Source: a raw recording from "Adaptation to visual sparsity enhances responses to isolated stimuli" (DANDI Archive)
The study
The authors image genetically targeted motion-vision neurons in the optic lobe of living, head-fixed Drosophila viewing light and dark patterns, and ask whether and how these cells adapt to stimulus sparsity, that is, whether contrast changes are rare and isolated or dense.

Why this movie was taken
It is one of many recordings across cell types in ON (brightening) and OFF (darkening) pathways, not chosen for what it shows, and may be uneventful. It shows Mi1 neurons, ON-pathway medulla cells, expressing the calcium indicator GCaMP6f (brighter = more calcium; genotype +;UASGC6f;R19F01) in a 2-7-day-old female. Top: fluorescence. Bottom: change from each pixel's median over the clip (grey none, white brighter, black dimmer). One optical plane; first minute of a 15 min recording; 195 frames, each averaging 4 raw frames, about 0.31 s apart at the stated 13 frames/s (the file also carries a conflicting rate of 3). Background subtracted and smoothed; large alignment jumps were undone in 211 raw frames, and motion and bleaching were not otherwise corrected. Speckle is photon noise; whole-image jumps and paired black and white edges may be motion; faint stripes may be stray stimulus light. Stimulus identity and times, and spatial scale, are not recorded; orientation may be rotated or mirrored.

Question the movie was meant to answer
Does Mi1 calcium fluorescence change during visual stimulation, and if so where and when?

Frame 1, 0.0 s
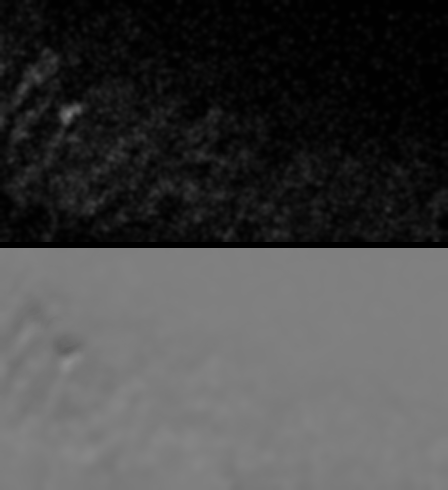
Mi1 neurons are columnar cells of the fly medulla, known from other work to occur about once per visual column, so the population maps the visual field. Each sends a neurite from a cell body in the outer cortex down through the neuropil, with arbors mainly in layers M1, M5 and M9-10. Photoreceptors drive L1, which hyperpolarises to brightening and releases less inhibitory glutamate. Mi1 is thereby released from inhibition, depolarises and admits calcium, although in other work this ON response also needs GABA receptors and is spread over several synapses (PMC6845231). Mi1 then excites T4 dendrites in M10, probably with acetylcholine (PMC5435463). GCaMP6f reports the calcium, smoothing fast changes over a few hundred milliseconds. The study asks whether such responses rescale when contrast changes are rare or dense.

Here the Mi1 population is at low fluorescence, with no group of columns standing out as active. Faint, roughly parallel streaks are probably neurites or arbors cut obliquely, and one compact bright spot with a thin process trailing from it may be a swelling or arbor of a single cell; the layer cannot be assigned. Its brightness could reflect more indicator or better focus as easily as more calcium. Paired dark and bright edges there indicate that the tissue sits slightly displaced from its median position, so they do not show a calcium response. Whether a stimulus is on is unknown.

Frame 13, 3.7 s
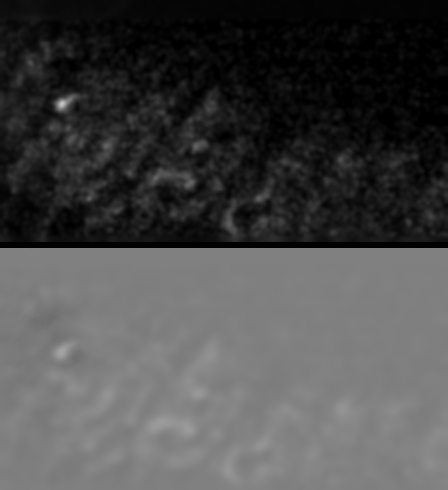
Mi1 neurons on the near side, where the parallel neurites and compact spot lie, make one brief calcium rise, and at 3.7 s the whole imaged population begins another. By 0.6 s the parallel neurites roughly triple their fluorescence, and the central arbors and arch rise about 1.5 to 2-fold. The far-side arbors stay flat, so the drive or its effect is confined to part of the population. The same neurites brighten and fade nearly in place, mostly by 1.8 s, at a speed that suits GCaMP6f and a transient ON input. As this comes within the first second, a change at the start of the recording may be the cause, but that is a guess.

The population is then at its quietest from about 2.5 to 3.4 s. Between 3.4 and 3.7 s near-side, central and far-side columns all gain about 2 to 2.7-fold. The tissue shifts slightly in that step, so some profiles may have come into focus, but an increase of similar proportion everywhere favours calcium entry across all columns, as a widespread brightening would produce.

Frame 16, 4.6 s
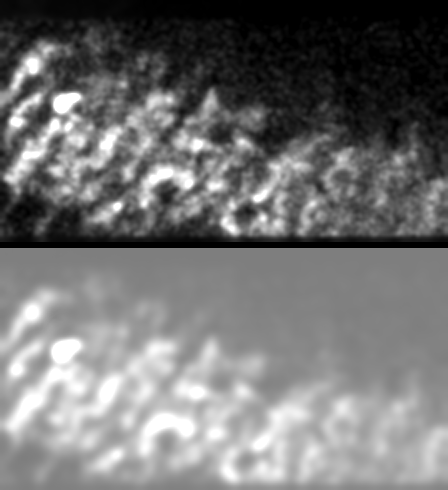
The Mi1 population now shows its strong calcium rise, practically synchronous from the near to the far side, probably because a brightening has reached all imaged columns at once and relieved them of L1-driven inhibition together. Between 3.7 and 4.0 s arbors across the neuropil brighten sharply, and by 4.3 s the central and far-side regions stand about 15-fold above their quiet level. The half-rise falls at about 3.9 s everywhere, with no drift in timing across the columns, so a full-field event such as a display coming on fits better than a moving feature. The compact spot, the central arch and the curved profiles farther across all keep their shape and place while tissue-free areas change by only about 1% as much, which favours calcium entry over movement or stray light.

The central arch is strongest near 4.3 s and slightly weaker at 4.6 s, so decay may be starting. The parallel neurites are bright at 4.6 s, but a straight-edged alignment gap hides them at 4.0 and 4.3 s, so they need not have responded late.

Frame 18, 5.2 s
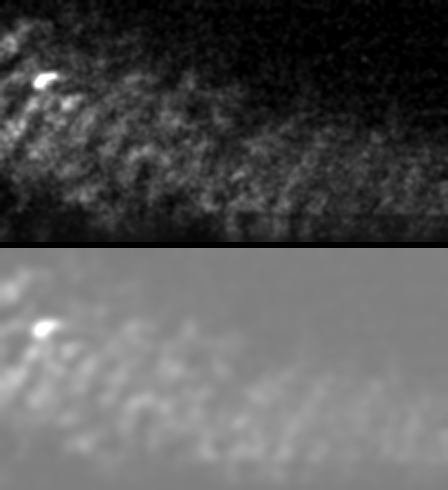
The Mi1 population is now recovering from its broad calcium rise, as extrusion and buffering outpace entry across many columns at once. By 4.9 s the central arch and the curved profiles farther across have dimmed clearly while holding their shape and place, so this first step is real calcium decay. The tissue shifts before 5.2 s and that frame is blurred, but fluorescence falls by then to about a third of its peak in both central and far-side regions, too broad and even a loss to be displacement alone.

Entry has probably slowed because the brightening ended or the response adapted. Renewed darkening is another possibility: in other work it makes L1 release more glutamate, which inhibits Mi1. Fluorescence stays at or above its median, so there is no sign of suppression below the usual level.

The parallel neurites fade less than the arch by 4.9 s, perhaps because their input lasted longer; their own peak time was hidden. The compact spot stays brightest but looks smaller by 5.2 s; display saturation could hide its earlier decline, so it need not retain calcium unusually long.

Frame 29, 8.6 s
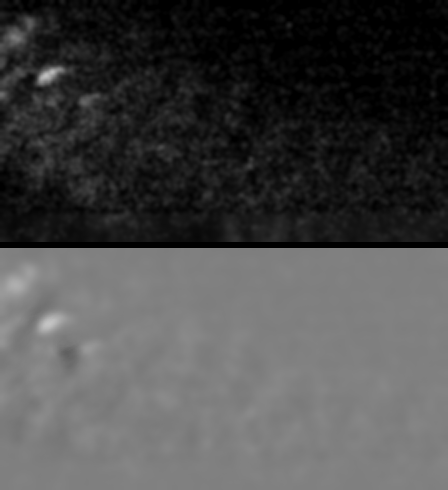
Mi1 columns raise calcium in order from the near side to the far side, probably because a brightening edge or bar crosses their visual map within a fraction of a second. The broad rise has largely decayed by 5.8 to 6.5 s. By 6.8 s the parallel neurites, the compact spot and nearby arbors brighten while the far side stays dim. The centre peaks at 7.1 s, and at 7.4 s the far-side arbors are brightest and the neurites have dimmed. The half-rise moves steadily across the neuropil, from about 6.65 s near the neurites to about 7.2 s at the far end.

The tissue jumps between 6.5 and 7.4 s and the spot changes form, but the graded order survives when the frames are aligned, so a focus shift does not explain it. A smooth progression favours a moving feature over two separate patches, though finely timed patches could mimic it.

The near and far sides have lost most of their gain by 8.0 s, and at 8.6 s the population is quiet; the spot's paired dark patch reflects displacement, not inhibition.

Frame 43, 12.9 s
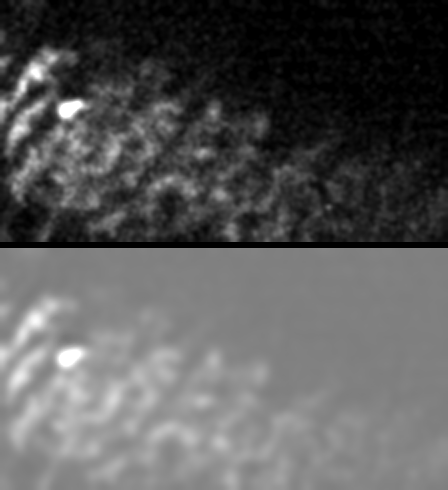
The Mi1 population stays near baseline for almost 4 s, then raises calcium in order from the far side to the near side, probably because a brightening feature crosses the visual map in the direction opposite to that at 6.8 to 7.4 s. The far-side arbors are already halfway up at 12.3 s while the near side is unchanged. At 12.6 s the far-side and central arbors are high and the parallel neurites still weak. By 12.9 s the neurites, the spot and the near central arbors peak, and the far side has lost about half its gain; it looks dim because it is past its peak, not because it was poorly recruited. The half-rise moves from about 12.2 s at the far end to about 12.8 s near the neurites, so calcium entry rather than refocusing explains the gain.

Between these responses the resting level is higher than before 3.7 s, about threefold in the parallel neurites and about 1.5-fold on the far side. This may be lasting calcium entry under a lit display, but slow change of focus or slow clearance could contribute. The compact spot's flicker follows tissue displacement.

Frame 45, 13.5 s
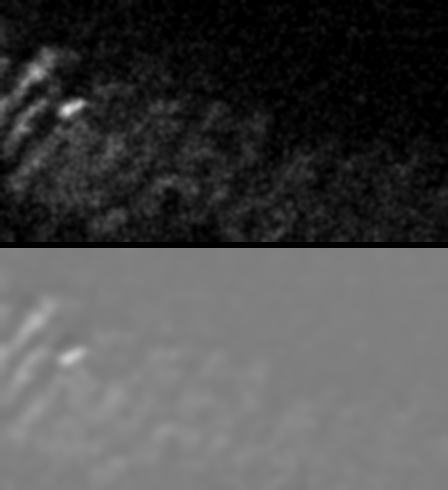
The Mi1 population clears its calcium within about 0.6 s, so entry probably dropped sharply soon after 12.9 s and left buffering and extrusion to dominate. The central arbors and arch lose much of their gain by 13.2 s and keep only about 15% of it at 13.5 s. They hold their shape and place meanwhile, so this is calcium decay rather than loss of focus. The speed is near what GCaMP6f itself allows, as expected after a transient ON response, although renewed darkening could also have cut off entry.

The far-side arbors are back at rest by 13.5 s and the parallel neurites and compact spot are fading last, still with about a fifth of their gain. This is the order expected when the far side was activated first and the near side last, so it need not mean slower clearance in the neurites. No second far-side rise follows.

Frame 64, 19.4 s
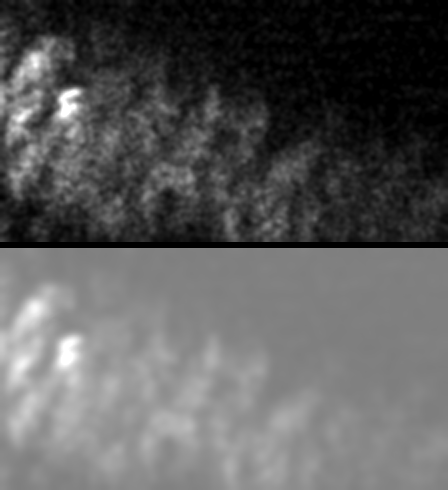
Mi1 columns raise calcium from the near side outward, probably because a brightening feature again crosses their visual map and lifts L1-driven inhibition column by column. At 19.1 s the parallel neurites, compact spot and nearest central arbors are already bright while the far side has barely moved. By 19.4 s the central arbors and arch are near their peak, and the far-side arbors are only beginning to climb. Their weaker signal here therefore marks an earlier phase of the response, not a smaller one. This is the near-to-far order of 6.8 to 7.4 s, opposite to the far-to-near order at 12.3 to 12.9 s.

Before this, no population response appears between 13.8 and 18.5 s. The spot alone is bright from 16.6 to 18.5 s, but the tissue shifts and the spot's form changes, so focus may explain it better than activity in one cell. The spot's two-lobed form at 19.4 s is probably motion within an averaged frame; the gain spans so much of the neuropil, with tissue-free areas still dark, that calcium entry remains the likelier cause.

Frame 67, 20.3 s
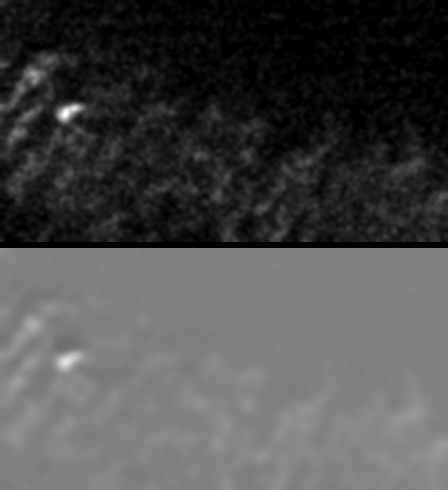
The Mi1 response finishes its passage from the near to the far side, and calcium then clears in the same order, probably because the brightening has moved on and extrusion and buffering outpace entry. Between 19.4 and 19.7 s the far-side arbors climb to their peak while the parallel neurites and near central arbors already dim. The tissue shifts and sharpens in that step, but the opposite changes on the two sides persist when the frames are aligned.

From 19.7 to 20.3 s the neurites and compact spot keep their place and form while fading, so this is real decay. By 20.3 s the neurites hold only about a tenth of their gain and the central arch is almost at its median, whereas the farthest arbors still hold nearly half. This is a full near-to-far sequence like that at 6.8 to 7.4 s. It also shows that the parallel neurites do not always outlast the rest: here the columns activated last recover last.

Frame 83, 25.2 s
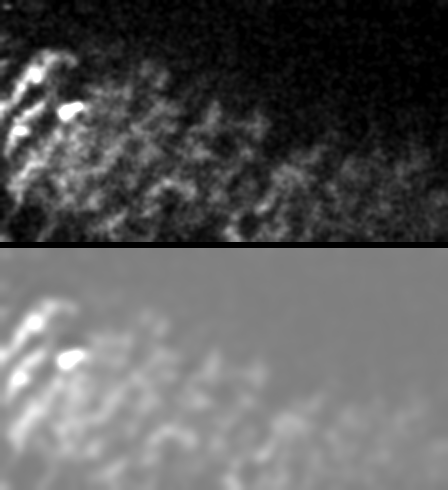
The Mi1 population returns to rest and then raises calcium again, this time from the far side to the near side, probably as a new brightening crosses the visual map in the reverse direction. The far-side gain has gone by about 21 s and little happens until a slight rise near 24.6 s. At 24.9 s the far-side arbors are already at their peak while the parallel neurites have made only about a quarter of their gain. By 25.2 s the neurites, near central arbors and arch are all bright. The far side looks weak beside them mainly because its rise started earlier and its signal is smaller. The compact spot keeps its form and place from 24.3 s, making this one of the clearest cases for calcium entry over refocusing.

These ordered responses have now come near 6.9, 12.5, 19.2 and 24.9 s, about every 6 s, and their direction has reversed each time. Such regular alternation suggests a feature that sweeps to and fro, and is hard to explain by an internal rhythm. The synchronous response near 4.3 s does not belong to this series.

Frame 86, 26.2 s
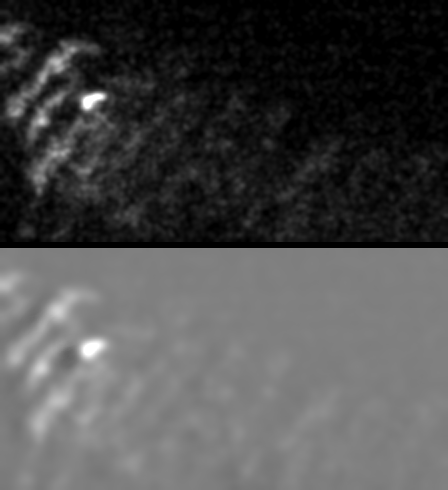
The Mi1 population clears its calcium in a staggered order, probably because the brightening leaves the far-side and central columns before it leaves the near side. Between 25.2 and 25.5 s the central arch and far-side arbors already dim, while the parallel neurites still climb to their peak. By 25.8 s the central arbors keep about a quarter of their gain and the neurites about 60%. The tissue stays nearly in place through 25.8 s, so this is calcium decay. By 26.2 s it has shifted, leaving a dark patch beside the spot that is not inhibition, but the neurites have continued to fade.

The lag fits the far-to-near sweep without any special property of the neurites. In the near-to-far response at 19.4 s the same neurites led and had nearly recovered by 20.3 s, when the far side was still raised, so a lasting difference in calcium handling between compartments is not needed. A smaller additional difference cannot be excluded.

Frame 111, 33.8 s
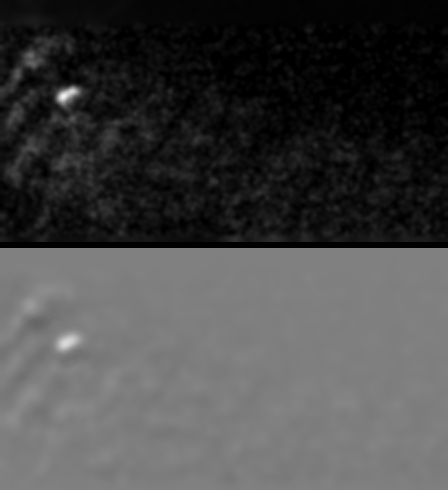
Mi1 neurons rest for several seconds, then raise calcium in order from the near side to the far side and clear it again, probably because a brightening feature once more crosses the visual map from that side. The parallel neurites have largely decayed by about 27.4 s, and the arbors are quiet through 30.8 s. At 31.1 s the parallel neurites, compact spot and nearest arbors are bright while the far side is at rest. At 31.4 s the central arbors, arch and nearer far-side profiles peak, and the farthest arbors peak only at 31.7 s as the near side fades. By 32.6 s the population is near baseline. The tissue jumps between 31.1 and 31.7 s, but the stepwise order survives alignment of the frames.

This comes about 6 s after the far-to-near response at 25 s and runs the other way, so the alternation continues. The size in the central arbors is similar to that of the earlier sweeps.

By 33.8 s the population is at rest. The compact spot alone brightens slightly, probably through displacement.

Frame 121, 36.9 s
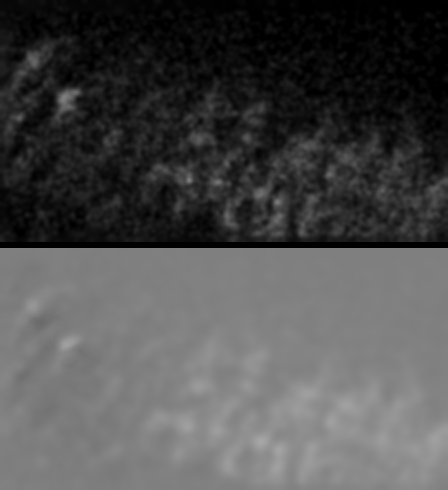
Mi1 neurons in the far-side columns raise calcium by 36.9 s while their near-side neighbours stay at rest, probably because a brightening feature is entering the visual map from the far side. At 36.6 s only the farthest arbors have begun to rise; by 36.9 s the far-side arbors are at their peak and the gain reaches the central arbors and arch, but not the parallel neurites. The tissue shifts and the compact spot changes form in that step, so refocusing may contribute to single profiles, but the advancing edge of a gain this broad, with tissue-free areas still dark, favours calcium entry.

The parallel neurites change little between 35.7 and 36.9 s. Paired dark edges show that their apparent brightening at 36.3 s is displacement, so no near-side response precedes this one.

The last sweep, at 31.1 to 31.7 s, ran from near to far. A far-side start about 5.7 s later in the central columns is what continued alternation would give, and this frame probably catches an early phase rather than a weaker response.

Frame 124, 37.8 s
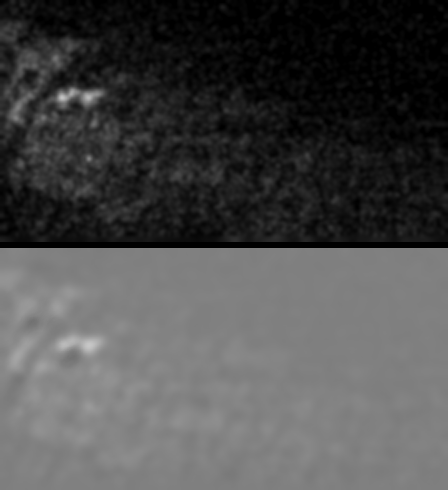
Mi1 neurons in the near-side columns now raise calcium just as the far-side columns lose theirs, so the response completes a far-to-near passage, probably with a brightening feature that crosses the visual map in that direction. Between 36.9 and 37.2 s the parallel neurites, compact spot and near central arbors brighten sharply, while the farthest arbors dim. The arch stays almost in place and the near-side gain is broad, which favours calcium entry, though the spot sharpens and refocusing may add to the contrast.

This repeats the far-to-near order seen near 12.5 and 25 s, with near-to-far responses near 19 and 31 s in between. The direction of the drive has therefore alternated on every repeat since 6.8 s.

By 37.5 s the central arbors have lost more than half of their gain and the parallel neurites little, as expected where the sweep ends. By 37.8 s the far side is near baseline and the near side is still fading. Tissue movement makes the exact decay rate less certain.

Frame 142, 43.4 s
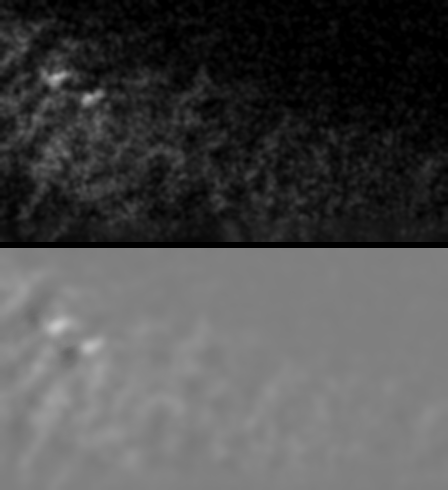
Mi1 neurons rest after the far-to-near response, then begin to raise calcium by 43.4 s, strongest on the near side and weaker with distance from it, probably as a brightening feature enters the visual map from the near side. All regions were weak at 42.5 s and still at 43.1 s, so this onset took no more than 0.3 s. The near-side and nearest central arbors roughly double, while the farthest gain much less. The compact spot appears twice, with a spacing that differs from its doubling at 41.5 s, so this is probably one structure moving within an averaged frame rather than a second active cell. Such motion could add refocusing, but the gain spans much of the neuropil. It comes about 6 s after the response at 37 s and starts on the opposite side, as continued alternation would predict.

In between, the parallel neurites and spot brighten slowly in place from 39.4 to about 40.5 s and fade by 41.2 s, while the central and far-side arbors do not change. The gain is small and much slower than the population responses, similar to other drifts of the resting level, so it may be a slow focus change as easily as weak local calcium entry.

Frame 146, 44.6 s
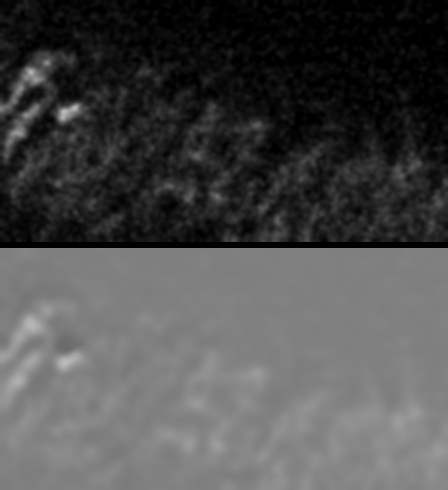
Mi1 columns complete a strong calcium rise in order from the near side to the far side and then clear most of it, probably because a brightening feature crosses the visual map and moves on. The modest gain at 43.4 s was therefore the leading phase. At 43.7 s the near-side neurites and near central arbors peak while the far-side arbors have only begun. At 44.0 s the arch and nearer far-side arbors peak, and the farthest arbors peak at 44.3 s, when the near side is already well into decay. The tissue shifts and sharpens between 43.7 and 44.0 s, but the order holds through 44.3 s, when it is still.

From 44.0 to 44.6 s the tissue stays nearly in place, so the dimming is real calcium decay. At 44.6 s the parallel neurites keep only about a fifth of their gain, whereas the farthest arbors keep about two thirds of theirs. The neurites still look bright because their signal is larger, but it is the far side, reached last, that recovers last.

In the central columns this comes about 6.7 s after the previous rise, within the slightly uneven spacing of the series.

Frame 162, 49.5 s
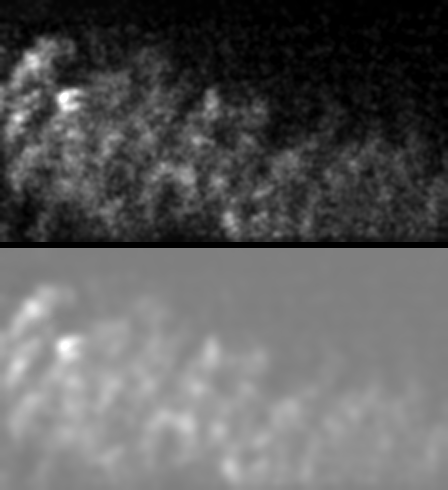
The Mi1 population finishes clearing its calcium, rests, then responds strongly again by 49.5 s, probably as a brightening feature crosses the visual map from the far side. The regions are back near rest by 45.5 s, and no population response appears from then to 48.6 s, when the compact spot's changes mostly follow displacement. After a slight rise in the near and central arbors at 48.9 s, the farthest arbors lead: at 49.2 s they have about 70% of their gain and the other regions 20 to 30%. At 49.5 s the far-side and central arbors and arch peak, and the parallel neurites are still climbing. The spot's doubled outline suggests some motion, but a gain filling most of the neuropil while tissue-free areas stay dark is mainly calcium entry.

Sweeps have recurred about every 6.1 s on average since 6.9 s, reversing direction each time, which favours a timed stimulus. The response shows no progressive weakening in the central arbors, although an unknown stimulus and varying focus prevent a test of adaptation.

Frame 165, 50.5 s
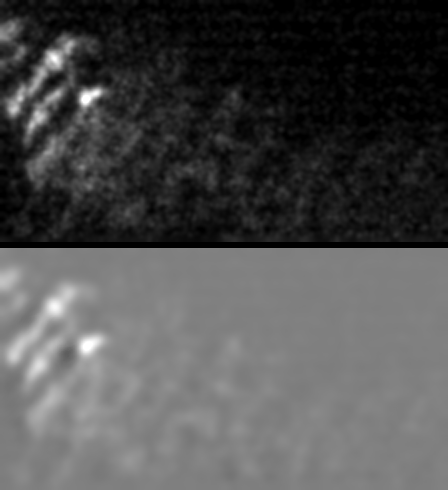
Mi1 neurons in the near-side columns reach peak calcium as the far-side columns already lose theirs, so the response completes another far-to-near passage, probably as a brightening feature reaches the near side last. Between 49.5 and 49.8 s the parallel neurites, the compact spot and nearby central arbors brighten, while the far-side arbors dim even though the image sharpens. Sharpening may exaggerate the near-side gain but does not readily explain the far-side loss. The far side at 49.5 s was therefore at its own peak rather than poorly recruited.

Motion blurs the 50.2 s frame, but at 50.5 s the neurites are sharp and the arch still faintly recognisable, so the fall is mostly calcium clearance. The neurites then hold nearly half of their gain, against about a sixth in the central arbors and a tenth at the far end. As in the other far-to-near responses, the columns reached last recover last; after the near-to-far response near 44 s the far side lagged instead, so the lag need not come from slower clearance in the neurites. The dark patch beside the spot reflects displacement.

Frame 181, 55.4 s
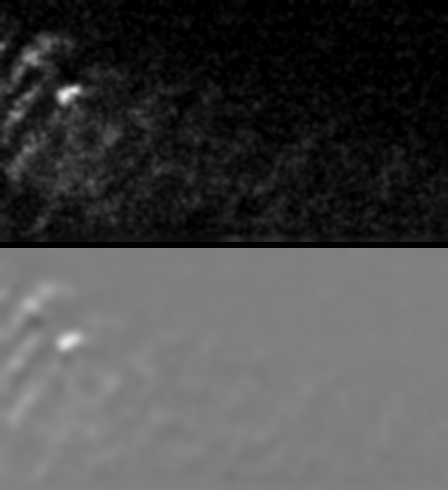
Mi1 neurons finish clearing the last response, rest for about 3 s, then begin to raise calcium again on the near side by 55.4 s, probably as a new brightening starts to lift L1-driven inhibition there. At 51.4 s the central and far-side arbors are close to their median while the parallel neurites are still raised, and by 52.0 s the neurites are near rest too. The tissue shifts between these frames, so this tail is only roughly timed. The population then stays quiet through 55.1 s.

By 55.4 s the parallel neurites, the compact spot and the nearest central arbors brighten, so this rise took about 0.3 s. The tissue has moved since 54.5 s, which may sharpen the spot, but the near-side gain remains when the frames are aligned. The far-side arbors and the arch gain little. This may be a weaker local response, but it is more likely the leading phase of a near-first sweep: it comes 5.6 s after the near-side peak at 49.8 s, and a near-to-far sweep is due after the far-to-near one.

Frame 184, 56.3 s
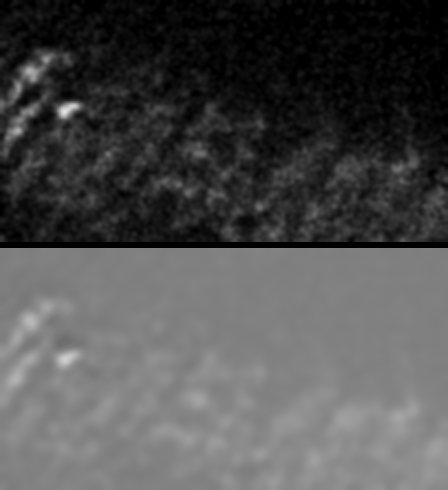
Mi1 columns raise calcium in order from the near side to the far side, probably because a brightening edge or bar sweeps across their visual map and lifts L1-driven inhibition column by column. The weak rise at 55.4 s was therefore the leading phase, not a smaller local response. By 55.7 s the parallel neurites, central arbors and arch are strongly bright, but the gain fades out before the farthest arbors. These brighten by 56.0 s, as the near-side central arbors already dim. The spot and arch stay in place between those frames, so this handover is hard to explain by refocusing.

The stepwise spread favours a moving feature over separate patches, although timed patches could mimic it. It runs opposite to the sequences near 37 and 49.5 s and with those near 7, 19, 31 and 44 s, so the direction has reversed on every repeat.

By 56.3 s all regions are clearing calcium with little displacement. The parallel neurites keep about a third of their gain, while the farthest arbors, reached last, still keep more than three quarters.

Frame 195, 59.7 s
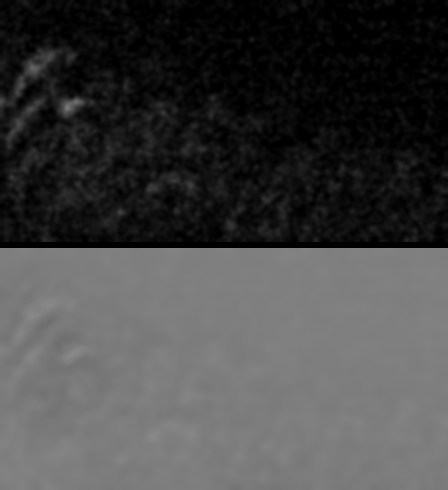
The Mi1 population clears the last of its calcium and returns to rest, probably because the brightening has passed and inhibition again holds the cells down. By 56.9 s the near and central arbors have lost nearly all of their gain and the farthest arbors keep about an eighth; by 57.5 s all are near their median. The compact spot stays almost in place from 56.3 to 56.9 s, so this is calcium clearance. The parallel neurites do not lag this time. They were reached first and recover first, which again ties the order of recovery to the direction of the sweep.

No population response appears from 57.5 to 59.7 s. The faint arch at 59.7 s and the paired light and dark edges along the neurites and spot are better explained by small displacement. The rest fits a drive recurring about every 6 s, with the next response not yet due.

The resting level of the parallel neurites is now little more than half of that between 8.6 and 12 s, so the elevation that followed the first broad response has declined slowly, through falling calcium, bleaching or focus. Inhibition below the resting level is not visible, but the low baseline would hide it.

